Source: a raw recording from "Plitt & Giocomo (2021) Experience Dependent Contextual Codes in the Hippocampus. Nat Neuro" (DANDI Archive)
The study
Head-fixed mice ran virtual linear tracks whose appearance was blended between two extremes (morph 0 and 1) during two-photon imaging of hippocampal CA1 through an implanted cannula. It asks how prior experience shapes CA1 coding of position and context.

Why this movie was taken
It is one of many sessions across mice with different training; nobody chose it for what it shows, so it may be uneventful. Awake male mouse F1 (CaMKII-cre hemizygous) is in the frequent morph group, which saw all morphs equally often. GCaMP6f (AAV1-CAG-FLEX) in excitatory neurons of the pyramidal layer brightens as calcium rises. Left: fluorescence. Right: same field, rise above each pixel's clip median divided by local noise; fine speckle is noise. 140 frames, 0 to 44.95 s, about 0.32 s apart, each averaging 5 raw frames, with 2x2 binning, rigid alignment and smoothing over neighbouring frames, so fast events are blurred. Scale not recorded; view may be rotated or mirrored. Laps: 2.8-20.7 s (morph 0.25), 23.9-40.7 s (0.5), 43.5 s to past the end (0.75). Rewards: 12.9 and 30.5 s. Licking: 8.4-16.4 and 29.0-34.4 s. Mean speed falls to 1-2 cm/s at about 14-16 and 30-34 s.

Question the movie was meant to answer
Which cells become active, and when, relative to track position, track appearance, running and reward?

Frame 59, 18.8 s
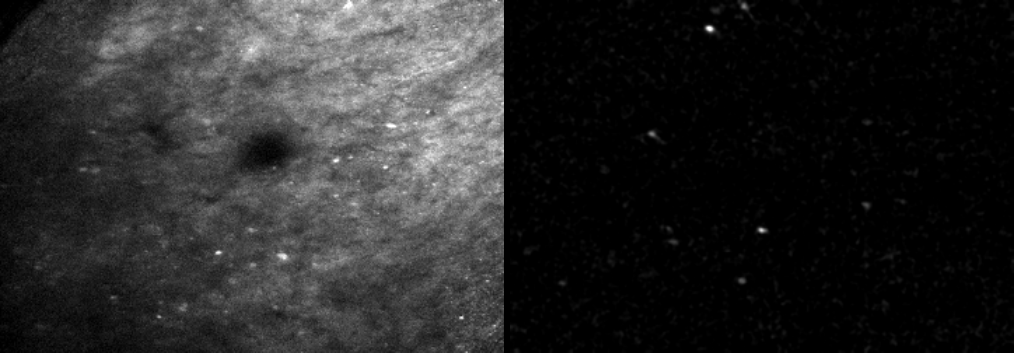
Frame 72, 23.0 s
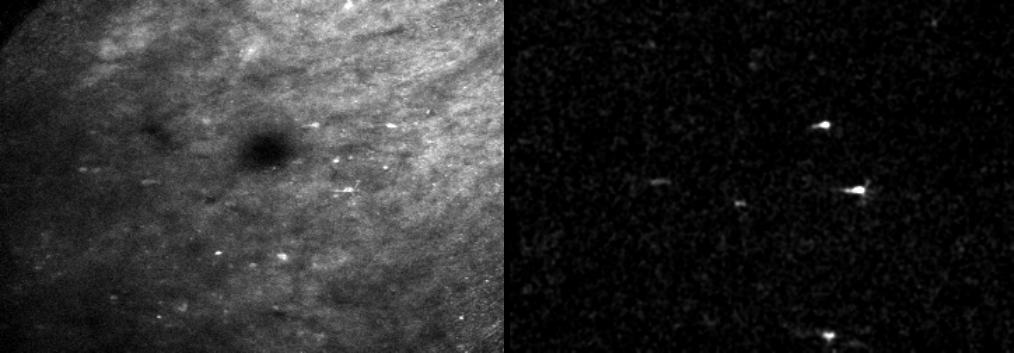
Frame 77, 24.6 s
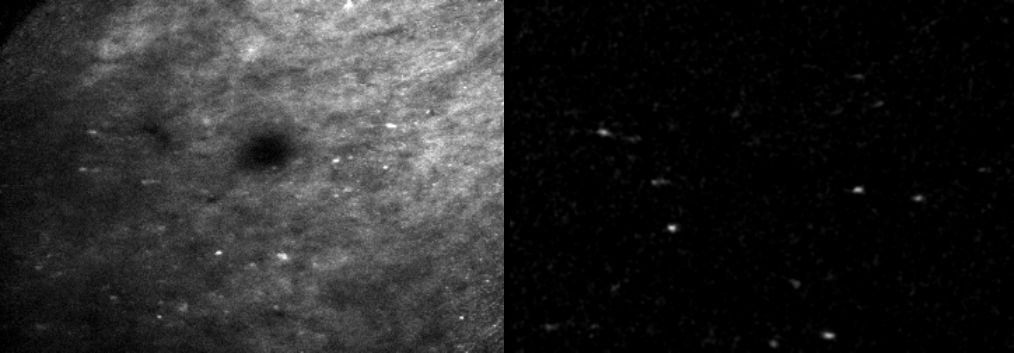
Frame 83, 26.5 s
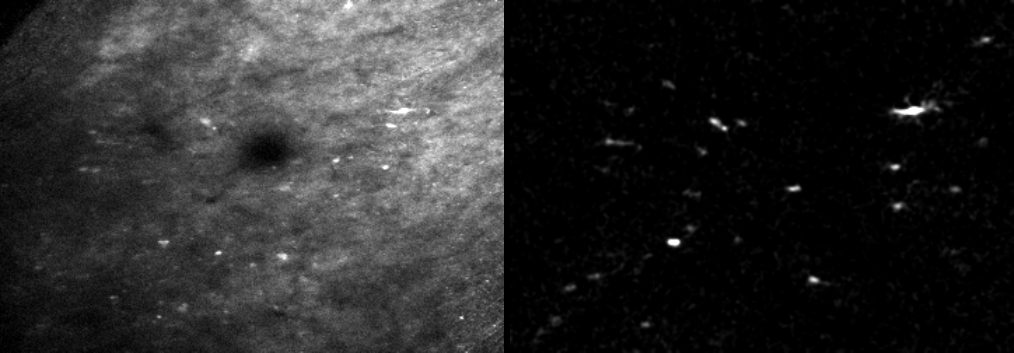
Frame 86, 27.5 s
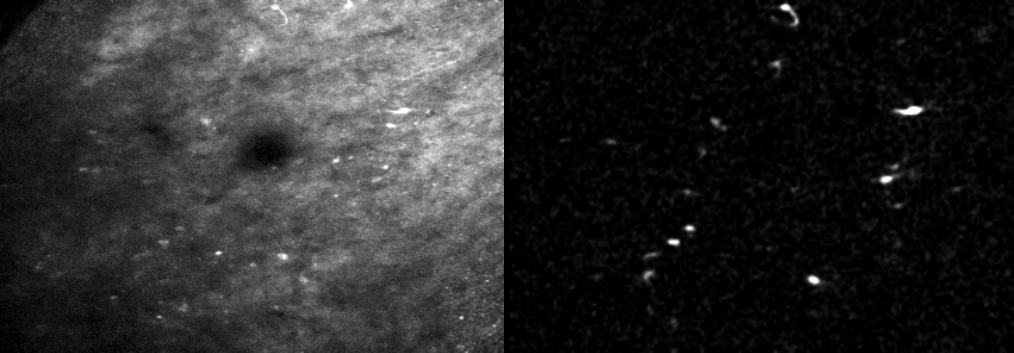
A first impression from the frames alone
The same three cells are co-active after both rewards, weakly the first time and strongly the second. Seen: at 16.5 s all three glow faintly in a nearly silent field. From 32.0 to 34.6 s the same three are almost the only active cells and are much brighter. The left-hand cell's presence at 16.5 s was not in the notes. Inference: this could be a small assembly for stopping or consumption whose gain grew, either with the second, longer slow period or with morph. The left-hand cell started before the second reward, so the three need not share a trigger. Chance is possible with two events.

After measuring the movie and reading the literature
One hippocampal cell fires after three reward pauses
Of three brain cells that glow together after two rewards, only one responds equally strongly to both, and again to a reward in another recording (3 of 3 rewards, 1 of 134 sites compared), so the trio does not simply grow stronger together, although whether the reward, the drinking or the stop drives that cell is untested.

The needed control cannot be run: neither clip of this field contains a full stop without reward. Anything said about reward, drinking or stopping as cause is inference, and rests on three rewards.

A mouse runs a virtual track and twice stops to drink while CA1 pyramidal cells are imaged. The first reader saw three cells glow weakly together after the first reward and strongly after the second.

Much of that is real. From 30.6 to 35 s the three are the strongest of 156 regions. Near 16.5 s all three are again above a common threshold, more overlap than shifted traces give (p=0.02), and well above inactive patches. I earlier failed to find this because my threshold was too high for cell A; that result is withdrawn.

But the three do not behave as one group that grew. A and B grew about threefold; C did not, peaking at 0.49 after the first reward and 0.52 after the second. Near 16 s A and B are rising while C only decays. Counter-evidence remains: outside the second stop B and C correlate at 0.52 (97th percentile of pairs), and A and B tend to rise together (0.34; 95th percentile 0.22). An A-B pair is therefore possible.

The best-supported result concerns one cell. C responds after 3 of 3 rewards in two sessions of the same field, at 341, 264 and 233 cm, and is the only one of 134 matched regions to do so. In the main clip that exceeds the field-wide maximum of all surrogates. In the second session its response, alone, is not exceptional for the field (p=0.63), and it has small events away from reward. A responds there too, but about four seconds late, when C has mostly decayed. B is hidden by a dark spot, so the trio is not tested outside this clip.

Processing could not easily create these events, since the unnormalised panel shows them and does not clip. It does matter: frames average five raw frames and are smoothed over neighbours, so onsets are good to about 0.3-0.6 s and C might start just before the first reward. The normalised panel clips on strong events. Each clip is 45 s from a session of over half an hour.

Cells that follow reward location are known; the nearest paper I opened is Sosa et al. (PMC12229899), with many trials and omission controls. The source paper was unreadable. What remains is one more example. Next test: align A, B and C to all rewarded and unrewarded stops in both full sessions.

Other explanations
1. A three-cell assembly with growing gain: about 10%. For: all three overlap at both stops (stop 1 p=0.02); the 16.0-17.2 s population pattern is the best early match to stop 2 (r=0.44, 0.363 without C, -0.017 without all three); B-C level correlation outside stop 2 is 0.52, 97th percentile of pairs. Against: C did not grow; C does not rise with A and B at stop 1; A-C is -0.10 in level and -0.05 in rises; A and C are sequential in the other session (1 of 1).
2. An A-B pair with growing response: about 20%. For: both grow about threefold and rise together near 16 s; rise correlation outside stop 2 is 0.34, above the 95th percentile (0.22) of pairs. Against: at stop 2 A leads B by about 1 s; A has bumps at 20.4 and 25.9 s, of which B shares only a small one near 20.7 s; B untestable elsewhere.
3. C is driven by stopping or licking rather than reward: about 45% as the detail of the best explanation; not separable.
4. C is a place cell at one position: under 5%; active at 3 of 3 separate reward positions.
5. Chance: about 15% for C (three events), about 30% for A and B at stop 1.
6. Focus, neuropil or display artefact: under 5%; inactive patches stay near zero and the unnormalised left panel shows the events.
7. Stop duration or morph controls A and B amplitude: untestable with 2 events.

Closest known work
PMC12229899 (Sosa et al. 2025; passages opened) is nearest: two-photon CA1 in virtual tracks with moved rewards. It reports cells that follow reward location (remap near reward, 4.8 ± 3.3%), more reward-relative fields after than before reward, some following running speed, and some followed cells keeping this across switch days amid turnover. Same: C's responses at several reward positions and in two sessions. Differs: they had many trials and omission controls; here 3 rewards and 1 cell. Left as new: only this particular cell and the changing order of A and C, not a new principle.
PMC7023678 (Gauthier & Tank 2018): not openable; known here only through Sosa et al.'s description of a subpopulation active at reward sites even when moved.
PMC13400744 (immobility in CA1; passages opened): place-bound firing during imposed immobility, modulated at behavioural state transitions. Same: firing during stops. Differs: silicon probes, imposed stops.

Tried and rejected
My first triple-overlap test is withdrawn: its threshold was inflated for A. The common threshold finds overlap at stop 1.
Active-set overlap between the two stops: 2 vs 1.3 expected, p=0.39 (0.15-0.72 for other windows), so no general stop state.
Population similarity: 13-17.2 s r=0.20, 21% of early windows as high; 16-17.2 s r=0.44, the highest early window, carried by the three cells.
A in the second session: circular p=0.45 over 0-4 s and 0.11 over 34.2-41 s; rank 24 and 6 of 146: not locked to reward onset.
B in the second session: no cell visible under the dark spot (match 0.29), uninformative.
Other mice: ROIs selective for rewarded vs unrewarded slow/licking windows were 4 vs 4, 31 vs 51, 7 vs 9: crude count does not isolate reward.

